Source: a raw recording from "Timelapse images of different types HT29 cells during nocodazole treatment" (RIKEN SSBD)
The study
The authors filmed cultured human HT29 colon carcinoma cells, which form apical cell-cell junctions poorly, while microtubules were depolymerised with nocodazole. The collection has seven recordings: this one, a 25 h DIC pair (nocodazole and an inferred control), and spinning-disc confocal movies of myosin light chain, of F-actin (with or without alphaE-catenin siRNA) and of a RhoA activity sensor.

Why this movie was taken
The record gives no separate reason; it appears to be the shorter, finely sampled label-free view of cells in 20 uM nocodazole. Greyscale is differential interference contrast (DIC): it shows cell outlines and surface relief, but no specific protein, and its shading is not a direct measure of height. One panel, full field, 512 by 512 pixels, one fixed contrast. 96 frames, 1 min apart according to the archive, 0 to 95 min after the first frame; the file has no per-frame times. Pixel size is unknown. Drug addition time is not recorded; it is inferred to be near the start, so a before-drug period cannot be assumed. There is no untreated control in this file.
Question the movie was meant to answer (inferred): do the shape, surface, position and mutual contacts of HT29 cells change during nocodazole treatment, and if so, how and when?

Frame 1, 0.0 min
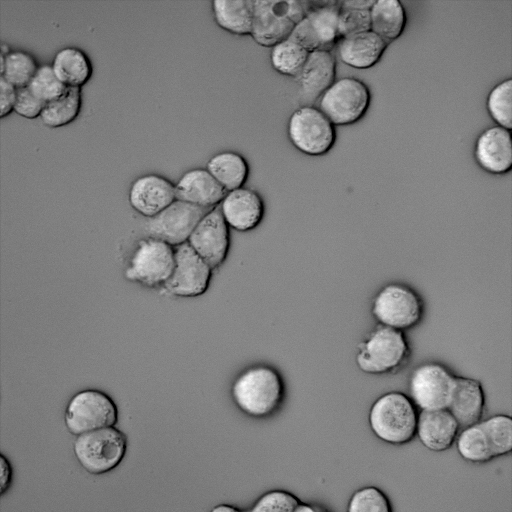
HT29 cells are colon epithelial cells whose shape depends on a balance: the actomyosin cortex pulls inward, while attachment to the substrate and cadherin-catenin contacts with neighbours resist it. Microtubules affect that balance. In other cells they hold the RhoA activator GEF-H1 inactive, and depolymerising them with nocodazole frees it, so RhoA and its kinase ROCK drive myosin II contraction. The experiment asks whether that added tension, if it arises here, rounds the cells, makes their surfaces bleb, or tightens or breaks their contacts; HT29 is informative because it forms apical junctions poorly.

At this first frame the cells are loosely cohesive, living as singles, pairs and small islands rather than a continuous sheet. Most are rounded with smooth margins and touch over short interfaces, as expected when cortical tension outweighs adhesion. The middle island is mixed: its inner cells are flatter and angular, meeting along straighter borders, and one extends a thin, faint margin toward open substrate, so some spreading persists. Beside it, one cell carries knobby protrusions that look like blebs, and a cell in a neighbouring pair is similarly rough. These could reflect early drug action, mitosis, or dying cells; without a confirmed pre-drug period, this frame cannot serve as an untreated baseline.

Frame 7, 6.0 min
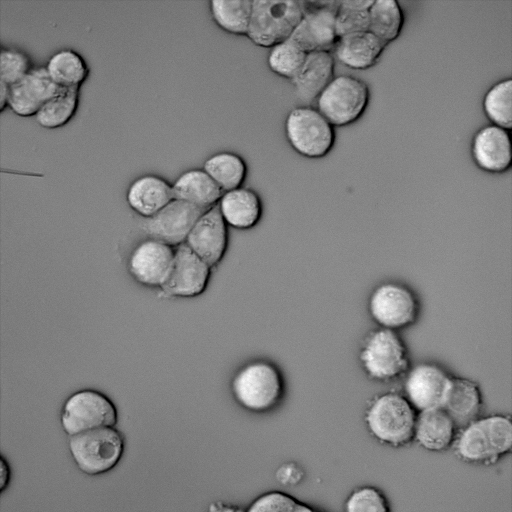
The lower-right group is switching into a contractile, blebbing state, one cell after another. The rough cell of the pair goes first: it draws in its side lobe over about four minutes and ends compact, studded with small knobs. Its round neighbour, smooth until about 4 min, then sprouts similar projections around its margin, and the elongated doublet beside it roughens too. Rising RhoA-ROCK-myosin tension could explain this: cortical pressure would pull in the lobe and push membrane off the cortex as blebs. DIC cannot show that pathway, nor fully separate blebs from other short protrusions.

The blebbing cell in the middle island does the opposite, becoming smooth and round within about two minutes. Its recovery makes death less likely there and shows that surface activity can be transient. The flatter island cells, lower-left pair and isolated cell stay smooth, so the response is not synchronous. Most contacts persist, suggesting that early blebbing does not require cells to separate.

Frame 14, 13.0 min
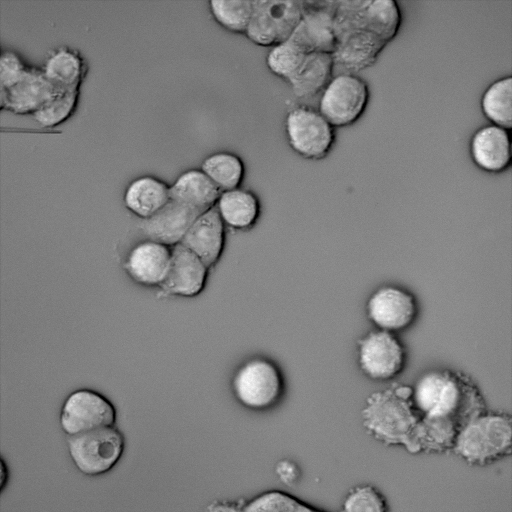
Blebbing becomes more violent in the lower-right group and begins in other islands, so the response is spreading through the population but still unevenly. The round cell beside the cluster changes most: its short knobs give way from about 8 min to larger, rounded protrusions that shift around its margin from minute to minute, including big bulges near its neighbour at 11-13 min. This turnover supports true blebs, probably membrane pushed off the cortex by internal pressure and later pulled back.

The same cell does not become more compact; its body broadens and its smooth rim is lost. Cells in the upper-left and top islands similarly roughen, and their borders blur as they appear flatter. Simple contractile rounding is therefore not the whole response; weakened cortical support, renewed spreading or early damage could contribute. The smooth, bright cell in the lower-right cluster shifts against its blebbing neighbours, perhaps pushed or pulled by them.

The lower-left pair, isolated cell and most of the middle island remain smooth. Islands largely hold together.

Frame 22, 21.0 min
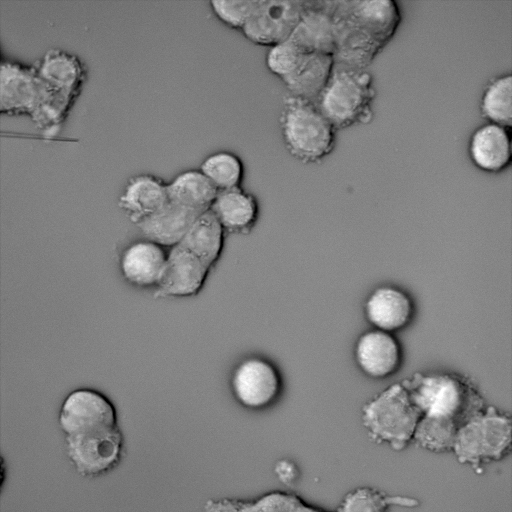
Blebbing has now reached every multicellular island, but each cell switches on its own schedule. The two outer cells of the top island follow one another within about three minutes: the lower shows its first knobs at 13-14 min and is covered by 15, its neighbour is still nearly smooth at 15 min, carries knobs by 17, and has large rounded bulges by 20-21 min. One outer cell of the middle island is fringed from about 15 min; another, and the lower cell of the lower-left pair, follow at about 18-21 min, while that cell's attached partner stays smooth. The upper cell of the right-edge pair begins at about 20 min. Such staggering suggests that each cell crosses its own threshold of cortical tension or cortex-membrane attachment.

The state is also reversible: the studded cell of the lower-right pair becomes smooth and round by 16 min and stays so, probably because its cortex re-formed beneath the membrane. In the violently blebbing cell, bulges pile up on the side facing this pair at 16-18 min, then shrink back. A cell at the bottom edge extends a long, finger-like process within about two minutes, perhaps a pressure-driven, elongated bleb.

Islands still hold together, and the isolated cell remains smooth.

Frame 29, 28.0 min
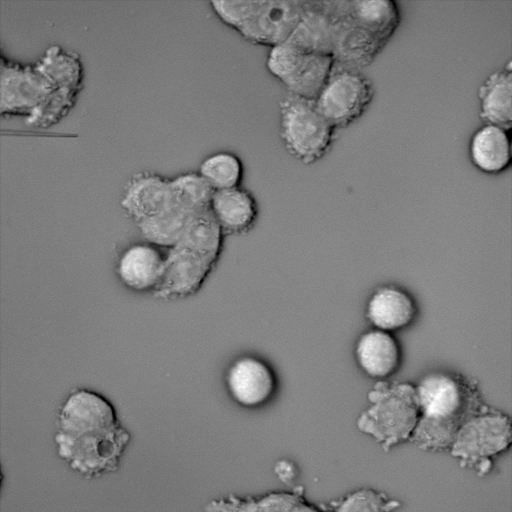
Blebbing keeps recruiting cells, and in those already active the blebs are getting larger. The upper cell of the right-edge pair, finely knobbed at 21 min, carries larger rounded bulges by 25-26 min while its touching partner stays smooth, so contact alone does not synchronise the response. In the lower-left pair, the lower cell's fine knobs give way to broad bulges, and its partner's margin starts to roughen. The violently blebbing cell likewise ends with bigger, lobed blebs, probably because membrane detaches from the cortex over wider patches or its repair lags.

Bulges are still being withdrawn: the top island's outer cell loses its large ones, and the bottom-edge cell's long process shortens, is joined by a second beside it at about 25-27 min, and ends as a stub, which fits elongated blebs but does not exclude another protrusion.

Inside the middle island, cells look flatter and their mutual borders fade as the outer margin roughens. They stay together, so this is not simple rounding; DIC cannot show whether junctions are lost or cells are overlapping. The isolated cell remains smooth.

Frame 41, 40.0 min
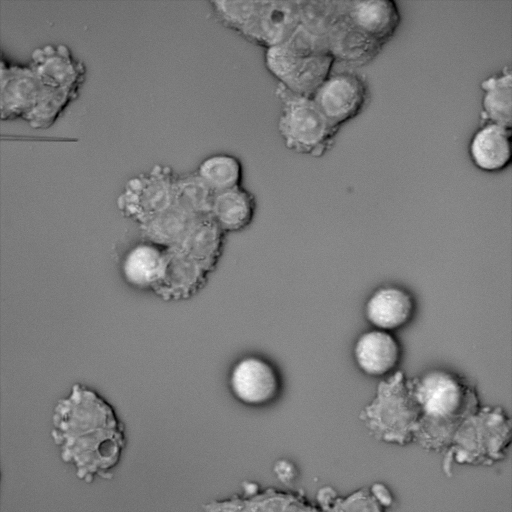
Blebbing now involves both cells of the lower-left pair and more of the middle island, with protrusions continually replaced. The pair's upper cell becomes studded by 30-32 min; a broad bulge on its partner's flank shrinks by 34 min, others form nearby, and by 40 min that side is comparatively smooth. Such turnover fits local membrane detachment followed by cortex repair and myosin-driven retraction. The pair's mutual border stays visible, so strong blebbing at free surfaces need not break the contact.

Bleb size does not simply increase with time: the violently blebbing cell loses its large lobes for shorter, jagged projections, while upper-left middle-island and bottom-edge cells grow larger bulges. In the top island, one outer cell regains a mostly smooth margin. The bright round cell of the middle island, smooth since about 2 min, starts to bulge on its contact side from about 37 min and begins to edge toward its neighbour. A lower-right cluster cell extends a thin, curved process at 37-40 min, not obviously a simple bleb.

The isolated cell and right-hand pair remain smooth spheres. A more uniform cortex, perhaps mitotic, could protect them, but DIC cannot establish this.

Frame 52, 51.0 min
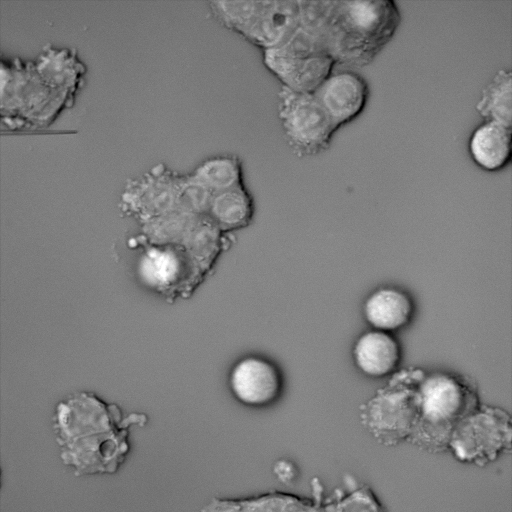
Island cells come into closer apposition while their free surfaces keep blebbing. In the middle island, two outer cells, one of which has just lost the fringe of blebs it carried until about 40 min, fill in the notch between them and become flatter and more angular, with a nearly straight shared outer margin. Raised contractility transmitted through intact contacts could do this, as could renewed spreading; DIC shows neither tension nor junction proteins.

The bright round cell on that island's opposite side moves inward throughout, by more than a third of its diameter, and now overlaps its neighbour. Its contact side keeps roughening, and by 49 min a knob-tipped process projects nearby. It may be pulled or squeezed onto the neighbour rather than crawling.

Blebs still turn over: a broad bulge at the island's lower end at 42 min is gone by 46. Longer, beaded processes now appear on the lower-left pair and bottom-edge cells, perhaps blebs growing from blebs or retraction-limited tubes. The cluster's curved process develops a knob, then withdraws, so it was transient.

The isolated cell and right-hand pair remain smooth.

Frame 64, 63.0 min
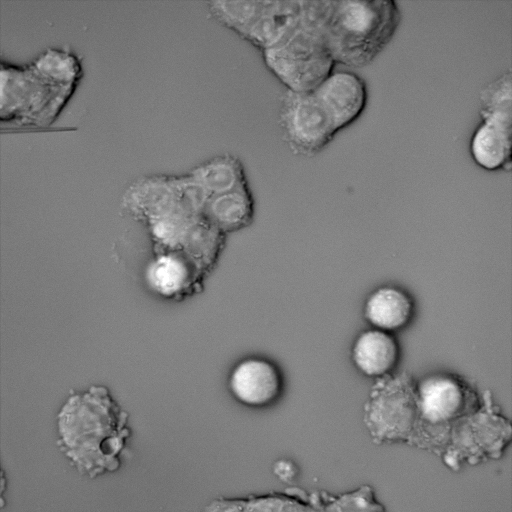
The middle island is now contracting inward while its edge calms. Its outline shrinks by about a tenth between 45 and 60 min. The outer cell beside the bright round one loses its large bulges by about 59 min, leaving a fine fringe; the flank between them pulls inward, and from 56 min an inner cell there looks brighter and more domed. Sustained myosin tension, with a cortex again holding the membrane, could both compact the flank and suppress large blebs; DIC cannot distinguish this from changed adhesion or pressure. The bright cell stops moving inward at about 60 min, and its knobbed process shortens to a stub and is gone by 63 min, so it was retractable.

The lower-left pair does not share this compaction: its footprint stays about as large as at 40 min, and the border between its cells remains visible. Its long process withdraws by 55 min and a second one shoots out at 60-62 min and is gone a minute later, while the rest of its surface keeps blebbing, as do the lower-right cluster and bottom-edge cells. At the right edge, the smooth round cell and its blebbing partner come to share a broader contact, so neighbours can join more closely while one of them blebs. The isolated cell and right-hand pair remain round and free of large blebs.

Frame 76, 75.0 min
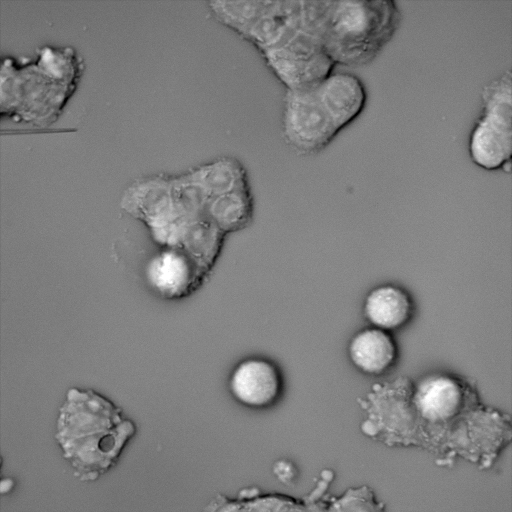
Population behaviour is splitting: the middle island and the pair attached to the top island are quieting and consolidating, while the small groups and cells at the field edges keep blebbing. In the middle island, the lower end loses its last coarse bulges between about 67 and 71 min, leaving a fine fringe and an even, curved margin. The left cell of the pair attached to the top island likewise smooths toward a fine fringe. Their cortex probably holds the membrane again, with shared contacts perhaps spreading the load; no junction marker is available to test this.

The lower-left pair's blebs coarsen and keep relocating, with inward-drawn margin between them, as expected if contractile cortex alternates with detached membrane. Its mutual border stays clear throughout. The lower-right cluster's long process peaks at about 64-65 min and has withdrawn by 71, while a bottom-edge cell grows a beaded one from about 71. Blebbing also revives in the upper-left island.

The isolated cell remains a smooth sphere. The right-hand pair stays round and free of large blebs, though tiny knobs come and go at its margin.

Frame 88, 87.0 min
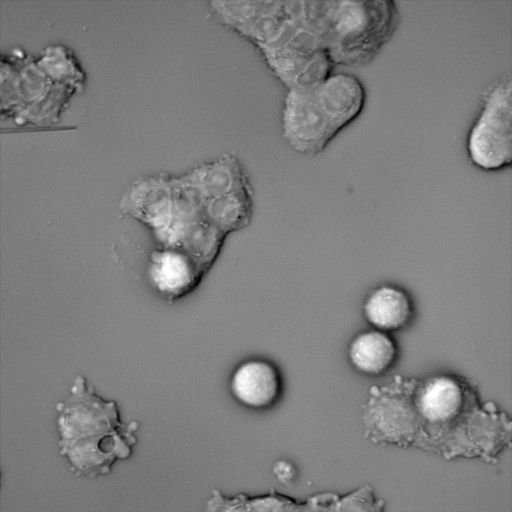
Cells are changing state locally, whatever the size of their group, which weakens the split between quiet large islands and blebbing small groups. In the middle island, one outer cell, with only a slight fringe until now, puts out a bulge at about 81 min and a thin process along its margin by 84-87, while the neighbour with which it shares the outer margin shows a thin, flat skirt and the lower end smooths further. The bright round cell bulges on its free side at about 79-81 min and carries a knob on its contact side at 87. Conversely, the bottom-edge cells withdraw their beaded process into a cluster of knobs by about 79-81 min, then become mostly smooth and angular. Cortical tension and membrane attachment probably fluctuate from patch to patch, so neither state is final.

In the upper-left island, a stalked knob persists on the flank from about 79 to 86 min and has shrunk by 87. A long process appears on the island's upper side within a minute at 86 min and is almost gone by 87, and the borders between its cells become clearer. The lower-left pair draws out a tapered point at its free upper end from about 83 min, and it and the lower-right cluster keep replacing blebs without separating. The right-hand pair remains round, with fine knobs now clear at the upper cell's margin from about 83 min; the isolated cell stays smooth.

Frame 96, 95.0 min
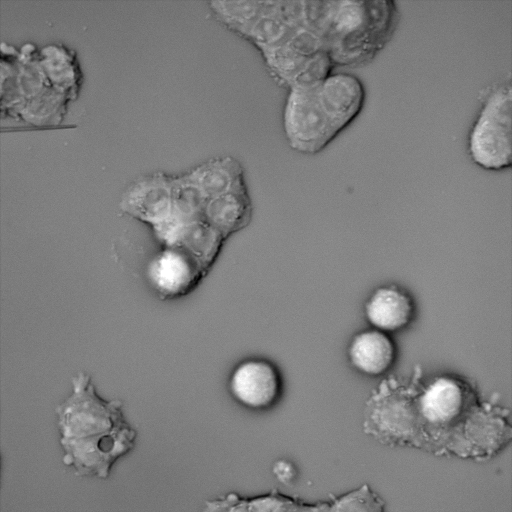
Cells keep switching between quiet and blebbing states to the end, and even long-smooth cells show some surface activity. The upper sphere of the right-hand pair keeps its finely knobbed margin, and by about 91 min the lower, previously smooth cell at the right edge is knobbed too, now broadly joined to its partner. Rounding may therefore limit or delay surface activity rather than prevent it. Only the isolated cell still looks wholly smooth.

Elsewhere, cortex probably recaptures detached membrane. The bright cell on the middle island withdraws its contact-side knob by about 89 min, and the left cell of the pair below the top island loses its fringe. The upper-left island's lower flank smooths by 91-92 min while bulges return along its upper side. The lower-left pair keeps its tapered upper point and becomes more angular, with inward-drawn margins between its corners, consistent with contraction against remaining attachments, although rounded blebs persist. The lower-right cluster grows finger-like projections from about 93 min.

Islands remain cohesive. Nocodazole-driven RhoA-myosin activation could explain this activity, but without an untreated control or molecular reporter, this movie cannot establish it.

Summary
HT29 cell shape reflects a contest between contractile actomyosin cortex, membrane-cortex attachment, and adhesion to substrate and neighbours. In other cells, microtubule loss frees GEF-H1 and raises RhoA-myosin contractility (PMC7399486), and in T cells nocodazole raises RhoA activity and causes blebbing that ROCK inhibition reduces (PMC2808253). The same pathway probably acts here, but this movie does not report it.

At 0 min most cells are smooth, rounded and loosely joined. Blebbing starts in a few cells by 6 min, spreads unevenly, involves most groups by 21 min and remains strong at 40 min. Blebs appear and withdraw within minutes, as expected if membrane detaches and the cortex then re-forms beneath it.

From about 44 min the middle island compacts, ending about 15% smaller in outline than at the start. By 75 min it and the pair attached to the top island have flatter cells, continuous margins and fewer large bulges. The lower-left pair behaves differently: its outline, blebs included, grows by about a quarter by 35 min and does not shrink back, and it ends angular and pointed. Other groups keep blebbing, with local switching until 95 min. The isolated cell stays a smooth sphere. Islands do not disperse, so blebbing, cohesion and flattening coexist; simple contractile rounding does not describe the outcome.

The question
Partly answered. Cell shape, surface and contacts clearly change. Surfaces go from mostly smooth (0 min) to widely blebbing (21 and 40 min), then to a mixture of quiet and active margins (75 and 95 min). Positions change modestly: the bright cell moves more than half its diameter onto the middle island between about 39 and 60 min. Notches between neighbours fill in, giving broader apposition and shared outer margins (40 versus 75 min), while groups stay together and cell borders persist.

The movie cannot show that nocodazole causes this: it has no untreated control, and drug timing is uncertain. DIC cannot identify RhoA, myosin or junction proteins, so closer apposition is not proof of stronger junctions. In a companion recording of other HT29 cells in nocodazole, myosin light chain gathers from a diffuse signal into bright foci by about 14 min, which fits rising contractility but also lacks an untreated control.

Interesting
1. Spheres resist blebbing. The isolated cell stays smooth, and the touching pair remains round after one member stops blebbing by 16 min, with only fine knobs later, clearest from about 83 min. Mitotic cortex or weak substrate adhesion could explain this. Confidence: high for the pattern, low for the cause. Test with DNA and phospho-histone H3 labels, and adhesive micropatterns.

2. Islands consolidate as coarse blebbing declines (compare 40, 75 and 95 min in the middle island and the pair attached to the top island). The lower-left pair, which keeps blebbing, does not compact. Tension may be redistributed through contacts, or cells may simply respread. Confidence: moderate for the association. Test with E-cadherin and myosin imaging, traction force microscopy, ROCK inhibition and alphaE-catenin depletion.

3. A round vacuole-like compartment persists in one vigorously blebbing cell from 0 to 95 min. A similar one in the top island shrinks slowly, turns angular from about 45-50 min, and collapses between about 76 and 91 min as its island flattens. These could be intracellular lumens with trapped apical membrane, or ordinary vacuoles. Confidence: high for persistence and collapse, low for identity. Test with ezrin, apical and lysosomal markers, and z-stacks.

